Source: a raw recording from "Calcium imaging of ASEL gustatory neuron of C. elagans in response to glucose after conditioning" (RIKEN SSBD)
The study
Adult worms were kept overnight on NaCl-free plates with 100 mM glucose (conditioned) or none (naive), then held in a microfluidic device while glucose at the nose was changed. Groups are naive wild type, conditioned wild type and conditioned unc-13(e51), a mutant defective in synaptic transmission.

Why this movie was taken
It is one of several recordings of conditioned unc-13(e51) animals, collected for comparison with the wild-type groups; it was not chosen for what it shows. It films the head, with the FRET calcium indicator YC2.60 in the taste neuron ASEL. Same field in three panels: CFP (left), YFP (middle), YFP/CFP ratio (right; blue 1.5 or less, red 3.4 or more; higher ratio means higher calcium). Ratio brightness follows total fluorescence; colour in dim or autofluorescent areas is not a calcium readout. 241 frames, about 0.546 s apart, about 131 s; 0.4 µm per pixel. Glucose starts at 15 mM, drops to 0 at about frame 101 (55 s) and returns to 15 mM at about frame 201 (109 s); switch frames are inferred from the protocol. Background-subtracted and smoothed; no motion, bleaching or bleed-through correction, so movement and focus also change brightness.

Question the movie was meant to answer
Does the YFP/CFP ratio in ASEL change when glucose is removed or returned in a conditioned unc-13 mutant, and if so when and in which direction?

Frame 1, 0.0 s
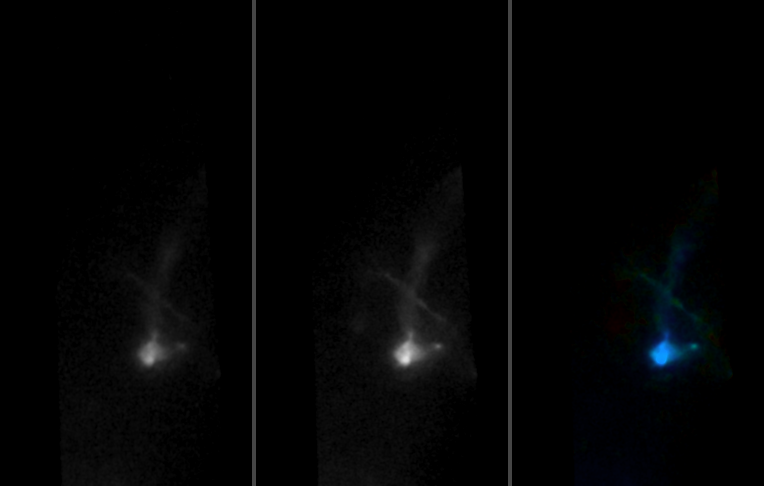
ASEL, a left-side head taste neuron, senses chemicals through a ciliated dendrite ending at the nose and passes the signal along an axon into the nerve ring. From work on salt sensing, ASEL is an ON cell: rising NaCl acts through receptor guanylyl cyclases, cGMP and TAX-2/TAX-4 channels, and the depolarisation opens the L-type calcium channel EGL-19 (PMC6401061). How it handles glucose is the question here. YC2.60 reports the resulting calcium, since binding increases energy transfer from CFP to YFP.

This animal was conditioned with glucose, without NaCl, and lacks normal UNC-13, which primes synaptic vesicles for release. A response to glucose removal or return would therefore probably arise in ASEL itself, or through signals that need little UNC-13, such as some neuropeptides or gap junctions.

Now, in steady 15 mM glucose, ASEL appears to be at rest: its soma is bright in both CFP and YFP but its ratio, about 1.8, lies near the low end of the scale. The blurred process running forward is probably the dendrite, with a ratio close to the soma's. The short side process is probably the start of the axon, and the thin oblique fibre the axon in the nerve ring. The fibre's higher ratio is too dim to read as higher calcium. One frame cannot show whether this baseline is stable.

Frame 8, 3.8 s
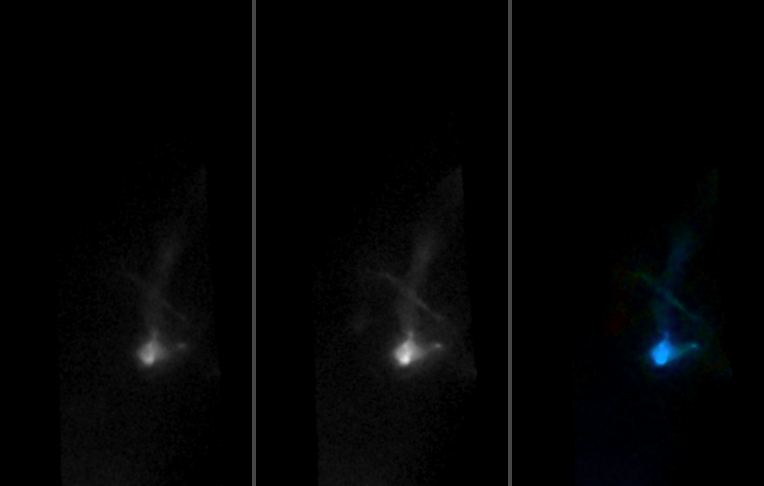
ASEL stays at rest through these first seconds of steady glucose: the soma's ratio holds near the low end of the scale, with CFP and YFP both steady and the cell in the same place. Small shifts in the axon start and nerve-ring fibre come and go between neighbouring frames, so they are probably noise in dim processes rather than local calcium signals.

A flat ratio means that calcium entry and removal are roughly balanced, with no spontaneous transient in the soma large enough to see here. That fits a constant stimulus, since in salt sensing ASEL responds mainly to changes in concentration, but it does not show that the cell detects glucose at all. Nor can it separate an adapted cell from one that simply ignores 15 mM glucose. Four seconds is also too short to rule out slow drift before glucose is removed.

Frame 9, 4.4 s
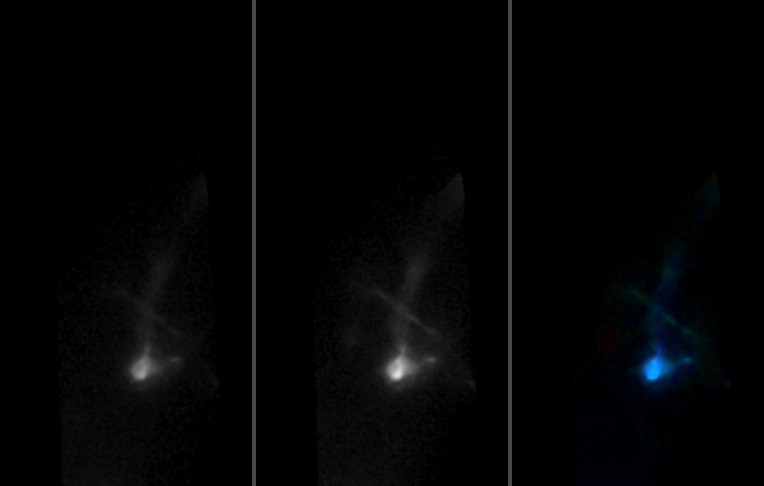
ASEL is carried backward, away from the nose, as the head shifts in the device, but its calcium does not visibly change. The soma, axon start, dendrite and nerve-ring fibre all move the same way by about one soma width within half a second and keep roughly their arrangement, so the tissue moves as a whole and the neuron is not changing shape. The soma's ratio stays at about 1.8, near the low end of the scale.

The cause of the shift is uncertain. Strong unc-13 mutants are known to be nearly paralysed, so it may come from residual synaptic drive, muscle activity that needs little neural input, or flow and pressure in the device. Glucose should still be at 15 mM, so there is no reason to link it to the stimulus.

The steady ratio suggests that this fast movement neither evokes an immediate calcium rise in the soma nor creates a false one. One shift cannot show that later movements will be as harmless.

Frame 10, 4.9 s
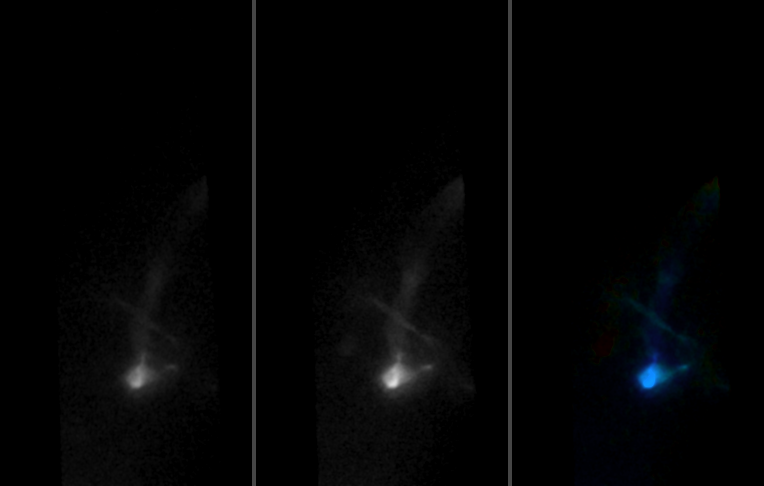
ASEL keeps being carried backward for a second half-second, so the head is making a continuing movement rather than a single jolt. The soma, axon start and nerve-ring fibre again move together, by roughly half a soma width, about half the first step, and keep nearly the same arrangement. A head-muscle contraction or a slide of the whole worm in the channel would both fit. The front end of the dim head tissue moves less, which would favour contraction, but its boundary may be set by the illuminated field, so this is weak evidence.

Calcium in the soma stays near baseline: its ratio remains near the low end, with any slight dip no larger than the flicker seen before. CFP and YFP both stay bright, so the soma is still well enough in focus to read. This second step strengthens the view that movement in steady glucose neither excites ASEL at once nor mimics a calcium rise.

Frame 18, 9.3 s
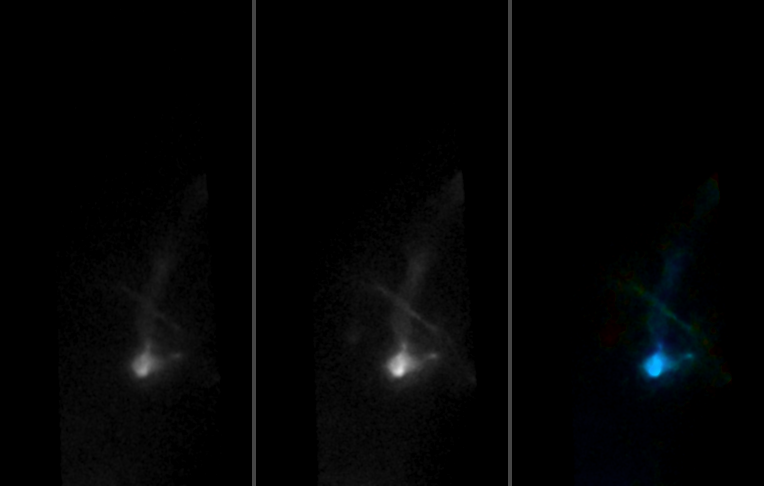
ASEL's calcium probably rises slightly without a planned stimulus. At about 7.1 s the soma's ratio steps up within roughly half a second and stays modestly raised to 9.3 s, still in the low part of the scale. The nerve-ring axon rises at the same step, most strongly at 7.1 to 7.6 s, then partly falls back. If real, this is a small depolarisation letting calcium into both compartments, with the thin axon clearing it faster because of its high surface-to-volume ratio.

The soma is almost still during the step, and the head moves toward the nose only afterward, partly undoing its earlier retreat, so movement is a poor explanation. The dendrite shifts slightly too, so a frame-wide brightness or background offset remains possible, and the dim axon is the weaker evidence.

Glucose should still be 15 mM, so this looks like spontaneous activity that does not need normal UNC-13. It revises the earlier picture of a quiet baseline: a small rise after the switch would not by itself prove a glucose response.

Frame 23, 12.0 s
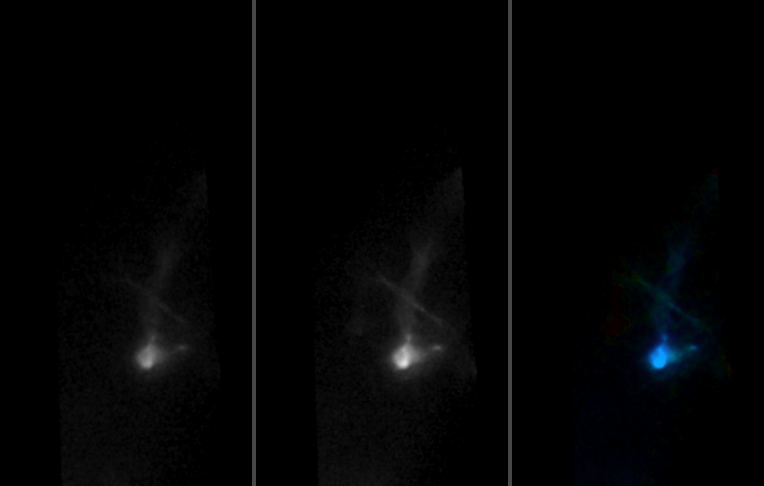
ASEL is probably returning toward its calcium baseline. The soma's ratio stays raised until about 9.8 s, then falls by 10.9 s and remains lower through 12.0 s. The nerve-ring axon loses much of its higher ratio over the same period, though it is still dim and noisy. A rise within about half a second, roughly three seconds raised and then a slower fall would suit a brief calcium entry that ends, leaving pumps such as PMCA and SERCA to clear the cytosol; slow release of calcium from YC2.60 may lengthen the tail.

The head is still easing toward the nose, carrying soma and axon together, so movement or focus could contribute to the fall in a way it could not easily explain the rise. The dendrite's ratio also drifts down, which keeps a shared background offset possible.

With glucose still presumably at 15 mM, the return favours a small spontaneous fluctuation over a lasting change in resting calcium. Any later glucose response should exceed or outlast it to be convincing.

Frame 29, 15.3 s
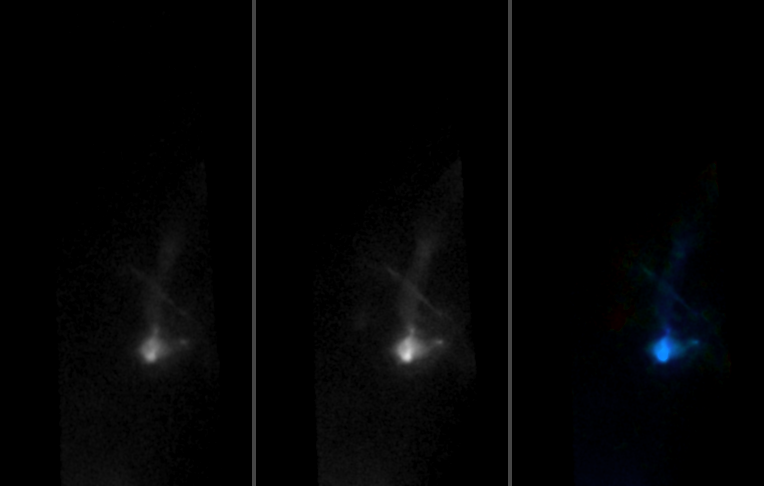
ASEL's calcium is back at its opening level and then appears to dip slightly below it, so the small spontaneous rise has ended. The soma's ratio is about 1.78 at 12.6 to 13.1 s, matching the first seconds, then slips to 1.72 at 13.6 s and stays near 1.73 through 15.3 s. Pumps clearing the extra calcium explain the return, but the later dip takes the cell below where it started. That would need slightly lower resting influx or a small optical change.

The dendrite, and less clearly the nerve-ring axon, also lie at or a little below their opening ratios. That fits calcium easing throughout the cell, but equally a shared change in background or focus, and the head is still easing slowly toward the nose, carrying soma and axon with it.

Glucose should still be 15 mM. ASEL's resting ratio therefore wanders by a few hundredths over seconds without a planned stimulus, and the response to removal must be judged against a longer baseline than these few frames.

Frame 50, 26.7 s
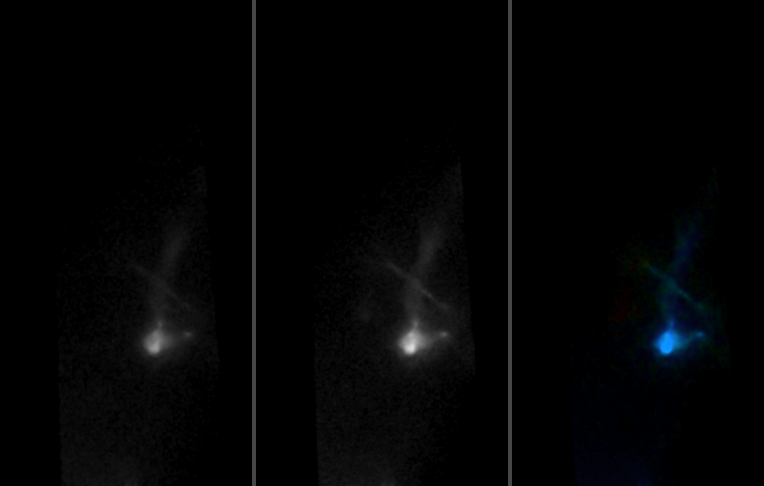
ASEL's soma drifts to its lowest calcium reading so far and then creeps back, still in presumably unchanged 15 mM glucose. Its ratio falls from about 1.73 to 1.66 at 18.6 s and then rises gradually to 1.76 at 26.7 s, close to where it started. Influx and clearance are therefore nearly balanced, with a slow wander rather than a transient. This gives a longer baseline against which to judge glucose removal.

The nerve-ring axon follows the same course: its ratio is lowest around 17 to 20 s and higher from about 20.7 s, most clearly at its far end, but only back to its opening level. The axon start rises a little too. A shared slow change in resting calcium would explain this better than calcium entry confined to the axon. However, the fibre is very faint in CFP, so a small background or focus error could exaggerate its swing.

The head eases further toward the nose, mostly by 17.5 s, as the soma's ratio falls, then stays nearly still. Movement could therefore contribute to the dip, but not easily to the later creep upward.

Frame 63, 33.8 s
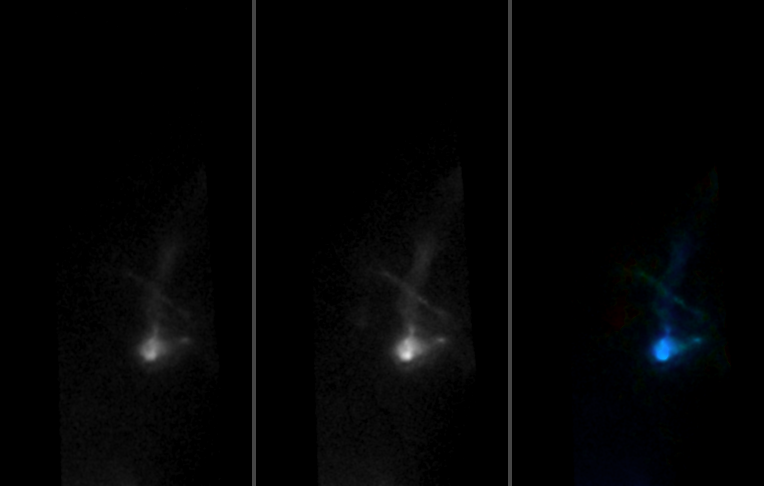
ASEL's soma stays near its low calcium baseline in what should still be steady 15 mM glucose, so influx and clearance remain roughly balanced. The ratio lifts very slightly, to about 1.82 at 29.5 to 30.0 s, but is back at 1.76 by 31.1 s, so I do not count it as a second transient.

The nerve-ring axon shows no consistent change: one stretch dips slightly and another drifts up, both by about as much as they vary from frame to frame. Without a clear matching change in the bright soma, this favours noise or background error in a fibre barely visible in CFP.

The head is nearly still until 32.8 s, then carries soma and axon backward together by about a third of a soma width within a second. The soma's ratio does not shift with it, again suggesting that modest movement neither excites ASEL detectably nor mimics a response.

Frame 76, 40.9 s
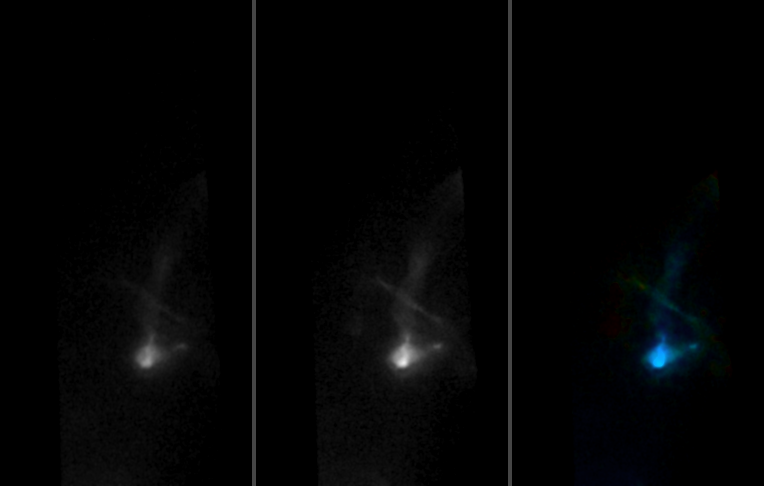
ASEL's calcium probably edges up again without a planned stimulus, in a smaller and slower way than at 7.1 s. The soma's ratio stays near 1.78 until 36.6 s, reaches about 1.85 by 37.7 s and remains there at 40.9 s, still low on the scale. That is about half the earlier rise, and it adds to the slow creep upward since about 18.6 s. The axon start and nerve-ring axon also rise at about 37 s, most clearly in the nerve ring. A slight depolarisation raising resting calcium influx in both compartments would explain this.

The head drifts slowly backward throughout, without a jump when the ratio rises. Because the ratio has tended to climb as the head moved back, a focus effect cannot be excluded. Yet at this same head position the soma read only about 1.78 in the opening seconds, so position alone is a poor explanation. The dendrite's ratio also lifts slightly, so a shared background offset remains possible, and the faint axon is weak support.

Glucose should still be 15 mM. If real, this suggests slow drift in ASEL's resting activity that does not need normal UNC-13, and the cell may not be at its lowest baseline when glucose is removed.

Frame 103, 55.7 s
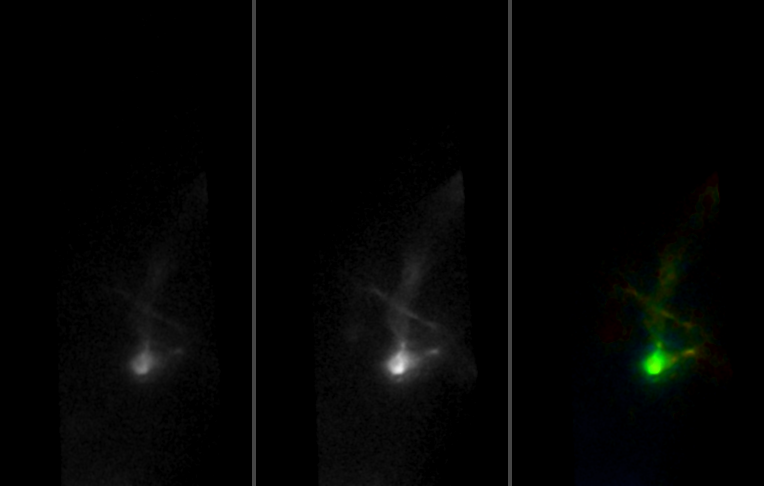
ASEL's calcium rises strongly at about the moment glucose is due to be removed. The soma's ratio is still low, 1.9 to 1.96, through 54.6 s, then reaches 2.24 at 55.1 s and 2.61, just above mid-scale, at 55.7 s, far beyond any earlier fluctuation. CFP dims while YFP brightens, as greater energy transfer in YC2.60 predicts and as movement or defocus alone would not. The dendrite and axon start lead slightly: at 55.1 s they have made nearly half of their rise, measured to the plateau level, and the soma only a quarter. Small volumes fill with calcium faster, and a depolarisation spreading through the cell from the nose would act this way. In salt responses EGL-19 channels carry such a signal in ASEL (PMC6401061).

ASEL thus appears to respond to glucose *decrease*, opposite in direction to its known salt ON response. Removal might lift a glucose-dependent inhibition. Because this is unc-13, normal synaptic input is probably not needed, though peptides or gap junctions remain possible. Flow or osmotic change at the switch could also contribute, and the switch time is only inferred.

Before this, the soma kept climbing slowly, from about 1.85 at 40.9 s to about 1.95 near 49 s, and then held near 1.9. That slow drift does not resemble the abrupt rise.

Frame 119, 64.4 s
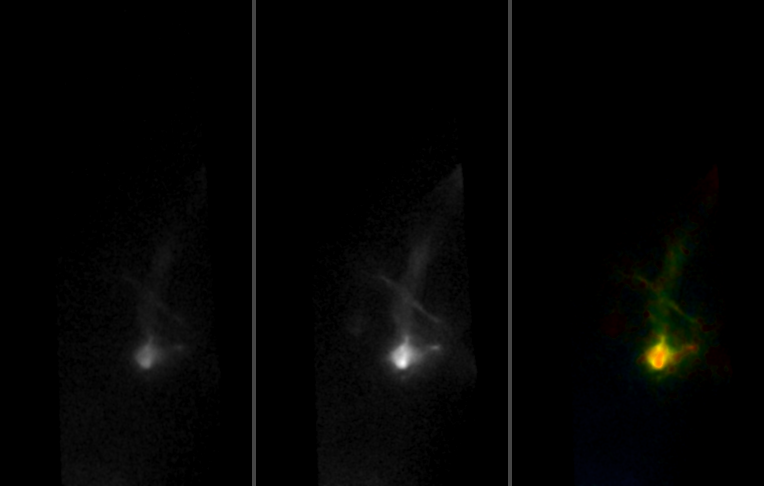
ASEL's calcium keeps climbing after the presumed switch to zero glucose and stays high for several seconds. The soma's ratio rises steeply until about 58.4 s, then stays high with wobbles and peaks near the top of the scale around 62.8 s. CFP dims while YFP stays bright, so this is increased energy transfer in YC2.60. The dendrite and nerve-ring axon also shift upward, fitting a depolarisation of the whole cell, though both are too dim to be strong evidence.

A rise held this long probably needs continuing influx, perhaps through voltage-gated channels. YC2.60 binds calcium tightly, so near-saturation could flatten the true peak. The persistence makes a brief jolt from flow less likely, but does not exclude an osmotic effect.

By 64.4 s the ratio has fallen and CFP has partly recovered, with glucose presumably still absent. Clearance may now exceed influx as the response adapts, but one lower reading cannot establish decay. The head's slow drift toward the nose does not explain the earlier rise.

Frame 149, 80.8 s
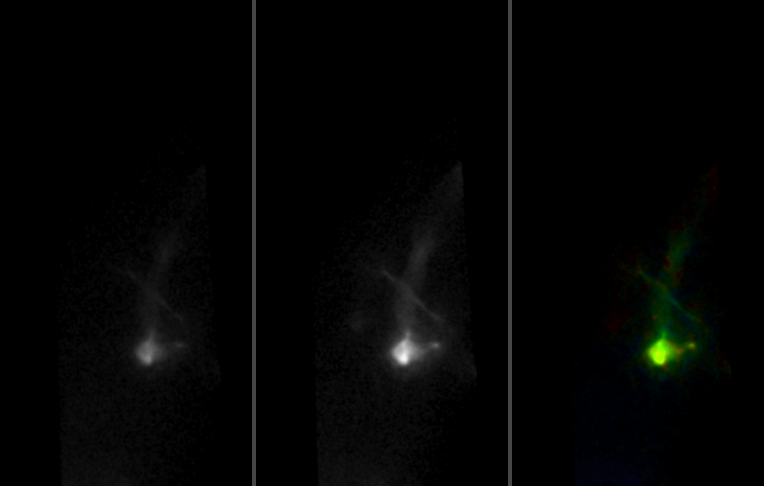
ASEL's calcium falls and then surges again while glucose is presumably still absent, so the response is not a single adapting rise. The soma's ratio declines from about 3.25 at 63.3 s to 2.32 at 71.0 s, losing about two thirds of the rise but staying above its level before removal. It turns up within about half a second, is at 2.9 by 73.7 s and holds near 3.0 to 3.1 from 74.8 to 79.1 s, then dips to 2.77 by 80.8 s. At the second high CFP dims while YFP stays bright, and CFP recovers afterward, as energy transfer in YC2.60 predicts. The head barely moves until a slight late shift toward the nose, so movement is a poor explanation.

The fall at 64.4 s therefore began a partial decline, not settled adaptation. A slow fall followed by a fast return suggests that influx weakens while pumps clear calcium, and then a renewed depolarisation reopens voltage-gated channels; calcium release from internal stores could contribute. The dendrite and nerve-ring axon dip and rise with the soma, fitting whole-cell activity, though both are dim. With UNC-13 impaired, the cycling probably arises within ASEL or through peptides or gap junctions. Two highs cannot establish a rhythm.

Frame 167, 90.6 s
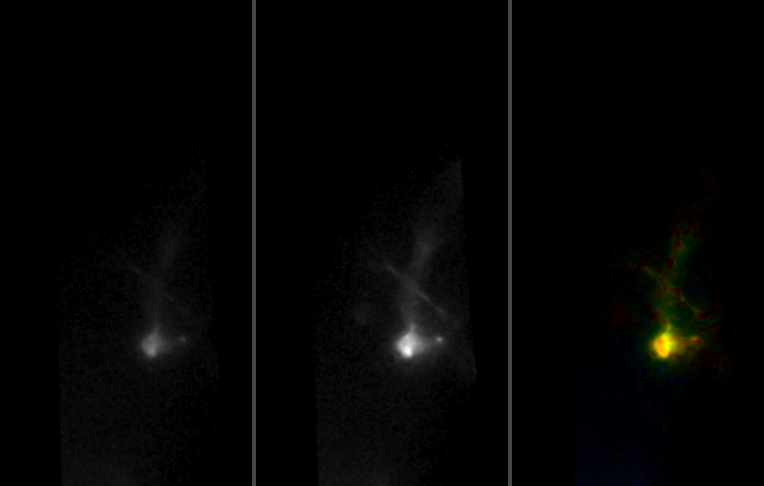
ASEL's calcium recovers from a shallow dip and settles on a high plateau while glucose is presumably still absent, so excitation outlasts removal by more than 30 s. The soma's ratio turns up from 2.77 at 80.8 s, well above mid-scale, reaches 3.0 by 84.1 s and then stays between about 3.0 and 3.1 through 90.6 s. CFP dims while YFP stays bright, again showing increased energy transfer in YC2.60. Most of the rise comes before the head shifts toward the nose, so movement is not the likely cause. The nerve-ring axon rises too, though it remains very faint.

This dip is far smaller than the one near 71 s, and the plateau has no distinct peak, so the activity looks like a lasting depolarisation with interruptions of unequal depth rather than a regular oscillation. Near-steady calcium means that influx and pumping are closely matched at a high level, although a tight-binding reporter may flatten changes near its ceiling. A sustained loss of glucose-dependent inhibition is one possible drive. The slight easing at 90.6 s is within the wobble of the plateau.

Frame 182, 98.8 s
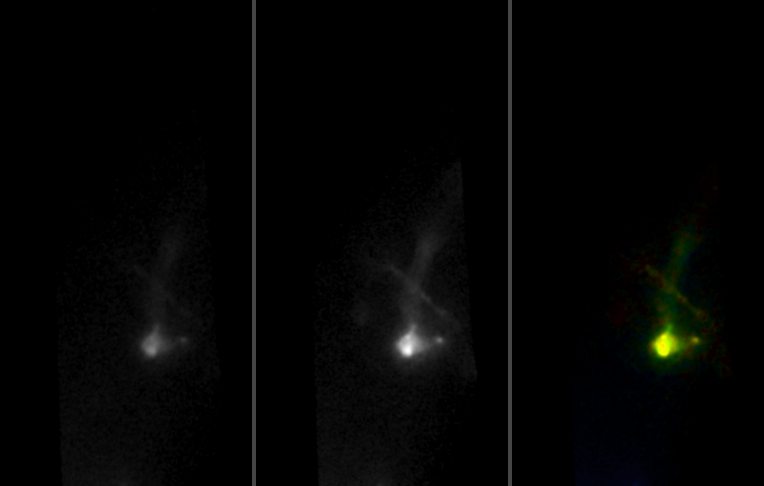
ASEL's high calcium plateau is interrupted by a shallow dip while glucose is presumably still absent. The soma's ratio holds near 3.05 through 93.3 s, so the easing at 90.6 s was a wobble in a plateau that lasted roughly 9 s. It then falls to 2.84 by 95.0 s and about 2.77 around 96.6 to 97.2 s, giving up only about a quarter of its elevation and staying well above mid-scale. The soma barely moves during the fall, so movement is a poor explanation.

A brief weakening of influx, with pumps clearing calcium meanwhile, would explain it. Repolarisation by potassium channels or inactivation of calcium channels could both do this. YC2.60 probably unloads over seconds (about 3 s for the related YC3.60, PMC4243560), so the calcium dip itself may be deeper and faster than the ratio shows. The axon start falls at the same time, while the blurred dendrite hardly changes, so a whole-cell fall in voltage is not established.

By 98.8 s the soma is up again at 2.90 and the axon start has stopped falling. The raised troughs suggest a lasting drive under the fluctuations. Return of glucose will therefore meet a fluctuating cell, so a single fall afterward will not prove suppression.

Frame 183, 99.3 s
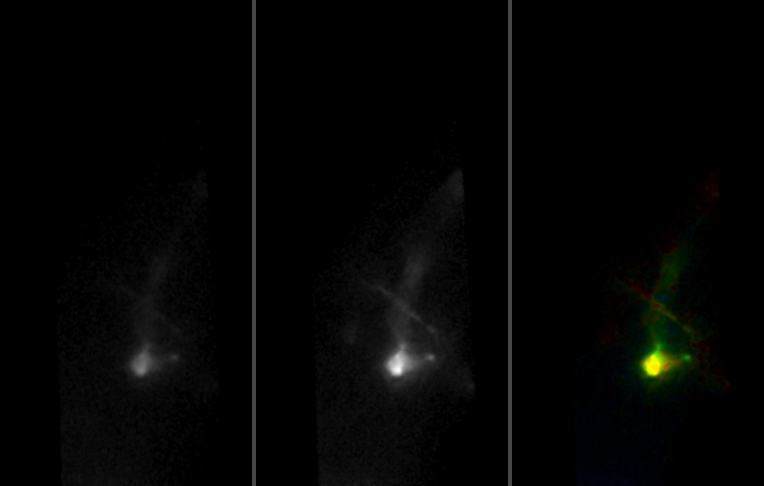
The head suddenly carries ASEL backward and sideways by more than one soma width in half a second, the largest jump noted so far. Soma, axon start, dendrite and nerve-ring axon move together and keep roughly their arrangement, so the tissue shifts around an unchanged neuron. Glucose should still be absent, with its return about 10 s away, so a head-muscle contraction or a slide in the device is likelier than a response to the switch.

ASEL's calcium stays high: the soma's ratio is 2.97, slightly above the 2.90 just before and well above mid-scale. The upturn began at about 97.7 s, before the jump, so it probably continues the recovery from the dip rather than following from the movement. The axon start reads lower while one flank of the soma reads higher, which suggests changed focus or imperfect CFP–YFP overlap during fast movement more than opposite calcium changes within the cell. Only the soma's centre is trustworthy here.

